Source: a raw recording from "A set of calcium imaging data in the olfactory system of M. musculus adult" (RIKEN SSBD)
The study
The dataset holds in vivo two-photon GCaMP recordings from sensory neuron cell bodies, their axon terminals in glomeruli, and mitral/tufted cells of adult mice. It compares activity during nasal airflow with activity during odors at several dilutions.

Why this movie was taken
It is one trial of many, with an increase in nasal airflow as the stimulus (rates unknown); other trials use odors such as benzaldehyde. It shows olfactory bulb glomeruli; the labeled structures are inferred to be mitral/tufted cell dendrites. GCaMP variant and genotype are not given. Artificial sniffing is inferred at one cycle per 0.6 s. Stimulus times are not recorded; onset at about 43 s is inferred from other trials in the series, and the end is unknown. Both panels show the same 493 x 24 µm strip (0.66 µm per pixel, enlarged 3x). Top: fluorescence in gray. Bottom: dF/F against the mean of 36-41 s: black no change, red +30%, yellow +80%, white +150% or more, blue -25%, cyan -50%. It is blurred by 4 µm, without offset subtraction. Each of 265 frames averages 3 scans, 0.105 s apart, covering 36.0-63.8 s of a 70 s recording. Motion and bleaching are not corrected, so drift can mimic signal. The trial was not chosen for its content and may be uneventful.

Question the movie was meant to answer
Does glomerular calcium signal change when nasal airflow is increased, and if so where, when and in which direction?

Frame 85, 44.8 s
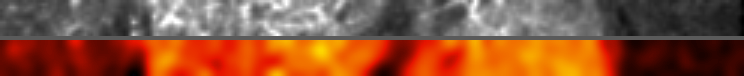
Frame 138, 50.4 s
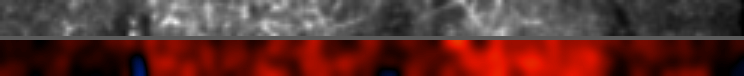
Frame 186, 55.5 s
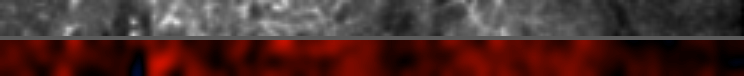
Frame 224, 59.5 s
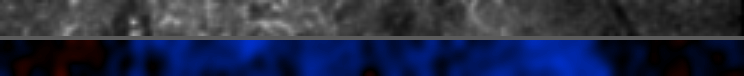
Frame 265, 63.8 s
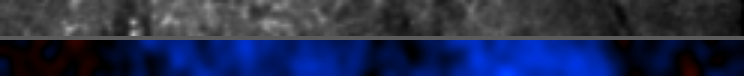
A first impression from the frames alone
Calcium undershoot restricted to the responsive glomeruli, lasting at least 7 s. Seen: the two stretches that rose at 43.7 s step below their own baseline between about 55.5 and 56.9 s. They stay there to the last frame, about 10% (larger) and 17% (smaller) below, while both flanks stay near baseline. The match between responding and depressed territory suggests an after-effect of activity, not bleaching of the whole field. Established: receptor neurons adapt, and GABA and dopamine can suppress their axonal release for seconds. Inference: the after-effect removes even the resting sniff or flow drive that is part of the baseline. Caveat: the smaller stretch already slid by about 1 point per second before onset, which if continued could explain its whole deficit. The larger stretch barely slid, so it is the stronger evidence.

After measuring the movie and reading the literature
After strong airflow, responding glomeruli go quiet
In one recording, when a 12-second rise in nasal airflow ended, both olfactory bulb stretches that had responded strongly fell about 10% and 17% below their own starting calcium level, and their beat with each artificial sniff shrank to roughly half, until the end of the movie about 7 seconds later.

The limits first. This is one airflow trial of one strip. Flow was not recorded, no no-stimulus trial exists here, and the one other movie repeats the mean undershoot in only 1 of 2 stretches, late.

The observation itself holds. Rising airflow excited two glomerular stretches by about 60-70%. Near 55.4 s, the offset time also seen in the odor trial, signal fell, and from 57 s to the end both lay below their own baseline, by about 10% and 17%. Depth is graded: below -5% in 25 of 26 strongly responding blocks, 5 of 15 intermediate and 0 of 8 weak.

On mean level alone a continued slide cannot be excluded; extrapolated lines reach similar depths. The artificial-sniff rhythm settles it better. It fell to 0.55 of baseline in the large stretch and 0.47 in the small one, where a pure loss of fluorescence predicts 0.90 and 0.83; 25 of 25 measurable strong blocks fall below that prediction. A brief focus change at 57-59 s is real, but structure recovers and the deficit does not. I had hoped to use the left flank as a spared control for the rhythm; its rhythm is too unstable in the baseline for that.

Could processing have produced this? The picture is a single optical plane, not a projection. Averaging 3 scans dampens the rhythm equally before and after. The 4 um blur mixes neighbours but cannot create a step. The unsubtracted detector offset makes dF/F too small but leaves modulation ratios unchanged. The excerpt matters more: baseline starts at 36 s and the last 6 s are missing, so earlier trend and recovery are unseen.

In the benzaldehyde trial the small stretch goes to -13% only after its long plateau. The large one has no mean undershoot after a larger response, yet its rhythm drops from 5-6% to about 1.2% and recovers to 4% within 6 s. A rhythm loss therefore followed both stimuli in both stretches, while the mean undershoot did not scale with response across trials. Indicator nonlinearity may add to the rhythm loss but does not explain it at an unchanged mean.

Seen, then, is an after-effect in the driven territory. The first reader's inference that resting drive is removed becomes: sniff-locked calcium about halves. Receptor adaptation, terminal inhibition and postsynaptic causes are untested; lower airflow after the step is the main rival.

The probable source paper (Iwata et al. 2017, inferred) could not be opened and may plot this strip. The nearest paper opened is PMC8059884, where mitral/tufted suppression came with glutamate below baseline. What is left as new is the weakened sniff rhythm after an airflow step: a new case of a known kind. Repeated steps with flow recorded would decide.

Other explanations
1. Airflow after the step lower than before it. For: flow not recorded; gives less mean and less rhythm in flow-sensitive glomeruli. Against: the rhythm also falls after odor, though odor delivery might change flow too. The left flank does not help decide, as its rhythm is too noisy. Likelihood 0.15-0.2.
2. Bleaching or continued slide. For: extrapolated means match, and the baseline starts only at 36 s. Against: step at offset, flat afterwards, weak responders spared, rhythm loss beyond the multiplicative prediction in 25 of 25 blocks (a synthetic 17% loss gives 0.83). Likelihood 0.05 as main cause; may add points in the small stretch.
3. Focus change. For: real dip in structure at 57-59 s. Against: it recovers, the deficit does not. Likelihood 0.03.
4. Absorption by dilated vessels. Against: presumed vessel band 7.3 um before, 6.6 um after; absorption would not cut fractional modulation this far. Likelihood 0.03.
5. Lateral inhibition from glomeruli active at offset, one possible mechanism. For: both flanks active while the small stretch falls after odor. Against: neither flank is notably active then in the airflow trial; sources outside the strip unseen.

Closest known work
Nearest opened: PMC8059884 (passages). Overtly suppressive mitral/tufted calcium responses were sparse and often came with glutamate input falling below baseline, possibly from receptor-neuron adaptation, receptor inhibition or loss of external tufted drive. Same: fall below baseline thought to reflect lost input. Differs: scored from odor onset to 0.5 s after offset, odor not airflow, not an after-effect of excitation. Left as new: a below-baseline level with a weakened sniff rhythm for seconds after an airflow step.
PMC4585128 (passages): 30 s of odor cuts later glomerular responses to 70% at 1 min, recovered by 6 min; title attributes it to reduced peripheral input. Differs: test responses to odor, not resting level or rhythm.
PMC3027679 (passages): in rats, nasal flow shapes bulbar patterns and stopping flow removes respiration-related LFP; no after-effect in the passages read.
PMC3578271 (passages): juxtaglomerular OFF and INHIBITED cells; other cell type and timing.
PMC7378796 (passages): sniff-locked calcium in receptor and projection neurons; no after-effect in the passages read.
PMC4672005, PMC8369031 (keyword passages): adaptation; no undershoot in what was returned. PMC8369031 cites Patterson et al. 2013 on an odor 'afterimage'; not opened, and the likeliest place for a prior description.

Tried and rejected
- Left-flank rhythm as a sparing control: rejected, because its baseline halves differ by 1.63.
- Sniff phase: fitted phase of the large stretch moved about 40 degrees in both trials, but best-fit frequency differs between windows, enough to cause it; not claimed.
- Bright arc near x 270 after offset: coincides with the whole-field structure dip; probable focus change, not an OFF cell.
- Vessel widening: only in the odor trial, where the bordering right glomerulus brightens and distorts the measure.
- Linear slide as full account: possible for the mean alone; rejected on the step, flat late level and rhythm loss.

